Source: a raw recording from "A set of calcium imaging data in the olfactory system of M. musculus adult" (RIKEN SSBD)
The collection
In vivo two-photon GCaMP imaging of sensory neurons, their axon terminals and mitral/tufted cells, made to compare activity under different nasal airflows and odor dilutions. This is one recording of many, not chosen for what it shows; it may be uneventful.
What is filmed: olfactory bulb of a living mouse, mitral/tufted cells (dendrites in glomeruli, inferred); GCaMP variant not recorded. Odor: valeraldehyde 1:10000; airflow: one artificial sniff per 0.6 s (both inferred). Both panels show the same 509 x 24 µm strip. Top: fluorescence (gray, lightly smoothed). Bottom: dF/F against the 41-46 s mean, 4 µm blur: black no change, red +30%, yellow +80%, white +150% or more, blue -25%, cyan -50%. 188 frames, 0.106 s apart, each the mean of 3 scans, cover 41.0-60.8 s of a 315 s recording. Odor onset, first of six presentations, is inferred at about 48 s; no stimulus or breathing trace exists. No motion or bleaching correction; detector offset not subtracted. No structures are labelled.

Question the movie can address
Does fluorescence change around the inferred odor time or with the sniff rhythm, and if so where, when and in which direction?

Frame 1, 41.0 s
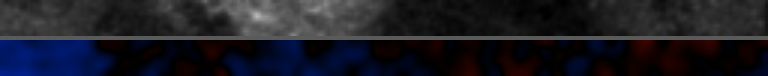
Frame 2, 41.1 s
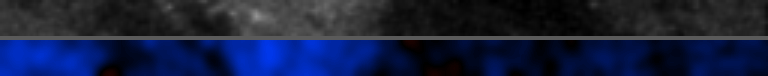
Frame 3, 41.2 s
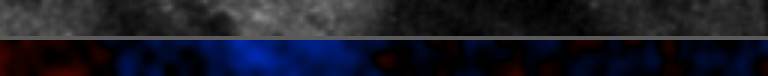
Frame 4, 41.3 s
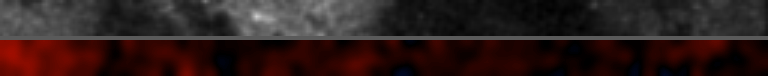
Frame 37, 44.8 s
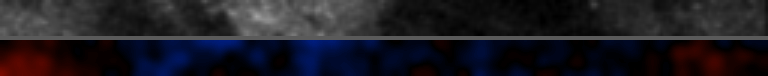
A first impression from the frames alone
Odor-free 0.6 s calcium rhythm in principal-cell tufts, with a glomerulus-specific order. Frames and kymograph show a regular cycle before and after the odor response, with the near-end glomerulus falling and rising ahead of the brightest and the far-end one weak and late. Earlier notes measured about 15% swings, a lead of about 0.06 s, and no cycle in the sister recording with continuous airflow. Airflow pulses therefore appear to drive bulb output without odor, and each glomerulus has its own gain and latency. Mechanosensory receptor-neuron input is the likely cause (inference). A small pulse-locked focus change remains possible, although one uniform shift would not easily give different phases.

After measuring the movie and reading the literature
Air pulses alone rhythmically drive smell-circuit output
In one mouse recording, three clusters of smell-relay nerve endings brighten and dim every 0.6 seconds with no odor given, apparently with each air pulse, and one cluster leads the others by about 0.06 seconds; the same effect has very probably been published by the group that made the recording.

What the movie cannot test comes first: there is no calcium-insensitive marker, pressure trace, nasal block or second periodic-airflow recording. The cause of the rhythm is therefore inferred.

What is seen is firm. Before any odor, all three bright patches of this strip of mouse olfactory bulb brighten and dim with a 0.60 s period, the inferred spacing of the artificial sniffs. Half-amplitudes are about 27%, 24% and 16%. The left patch leads both others in 26 of 26 single cycles outside the odor response. Before odor its lead over the bright patch is 0.060 s, while the far patch trails the bright one by only 0.017 s, so the sound description is one early patch and two nearly synchronous ones. In the one continuous-airflow movie of the same field, the frequency is not special, although its odor response is plain.

Processing did not create this. Averaging three scans preserves a 0.06 s lag in simulation, the gray panel has fixed contrast, and the excerpt includes many cycles. In-plane correction leaves amplitudes and lags unchanged.

The strongest evidence against a pure calcium reading is that fine contrast relative to brightness also cycles, clearly in the bright patch (R2 0.73) and moderately in the left (0.39). A focus cycle could do that. In the bright patch the sister movie has the same contrast-brightness relation without air pulses, so focus is not needed. In the left and far patches the relation does not match the sister. A small axial contribution, including to the left lead, stays open. As sole cause it is unlikely, given the size of the brightness change and the phase step at a patch border.

The best reading is airflow-locked calcium in mitral/tufted dendrites with patch-dependent phase (about 0.87), driven mainly by mechanosensory receptor neurons (about 0.7, untested). Odor traces in the air line are not excluded. Glomerulus-specific gain is weak.

It is not new. The record describes an airflow comparison matching Iwata, Kiyonari and Imai 2017, which could not be opened. Papers that were read say it reports glomerulus-specific projection-neuron oscillations from sniff-induced mechanosensation and airflow responses in about 80% of glomeruli at mitral dendrites. The nearest opened study, PMC7378796, shows sniff-locked calcium in glomeruli and principal neurons. PMC6597857 found clean-air responses rare at cell bodies at a slower rate.

One detail is left over. After odor the far patch, 1 of 3, lags the left by 0.136 instead of 0.078 s (p=0.001; control p=1.0), shrinking near the end. Part of this is a 0.015 s advance of the left patch. With one presentation, lingering odor or slow recovery suffices.

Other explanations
1. Pulse-locked axial or tissue motion as main cause (about 0.08). For: contrast cycle in bright and left patches, with no matching control for left. Against: 60% peak-to-trough brightness change with at most about 0.13 um cyclic in-plane shift, and a 0.06 s phase step at a patch border. A small added share is quite possible and could bias the left lead.
2. Residual odor or unclean air carried by each pulse instead of force (about 0.2 as driver). For: pixels cannot exclude it. Against: the rhythm is full-size before the first inferred presentation.
3. Central breathing drive or intrinsic bursting (about 0.1 as main driver). Against: no such rhythm under continuous flow.
4. Laser flicker, scan timing, frame averaging or display scaling (about 0.01). Against: absent in the sister, phase differs by patch, fixed gray contrast, averaging simulation preserves lag.
5. Blood flow or heartbeat (about 0.02). Against: fixed 0.60 s period, absent in the sister field.

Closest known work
Nearest opened: PMC7378796. Same: sniff-locked GCaMP6f in most receptor-axon glomeruli (100% anesthetized, 90.3% awake, warped alignment) and in principal neurons, with distributed phases. Differs: natural breathing, not imposed pulses against continuous flow.
Nearest overall, not opened: Iwata et al. 2017 (no PMC id; described). Same: airflow-driven, glomerulus-specific oscillation in mitral/tufted cells. No difference established.
PMC12506969 (opened): cites that result; studies airflow discrimination and interneurons.
PMC13116878 (opened): summarizes airflow responses in axons and mitral dendrites; own data are basal maps.
PMC6597857 (opened): artificial inhalation at 0.25 Hz; clean-air responses in 9.5% of superficial tufted and 0 of 89 mitral cells. This goes against a universal odor-free drive at cell bodies; rate and readout differ.
PMC3432043 (opened by keyword): respiration-related slow oscillations in rat mitral/tufted cells.
PMC6596515 (Wu 2017, could not be opened).
Left as new: nothing in the main claim; only the post-odor lag, unverified.

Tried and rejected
The first motion script failed on a library argument and was replaced by a gradient fit with an imposed-shift control. Strict gain ranking was dropped because it depends on offset. A distinctly late far patch before odor was reduced to 0.017 s. A focus cycle was tested by fine contrast: explained by the sister control in the bright patch, not settled in the left or far patches. One search for phase change outlasting odor found no match. Only 19.8 of 315 s is available, so the other five presentations could not be tested.

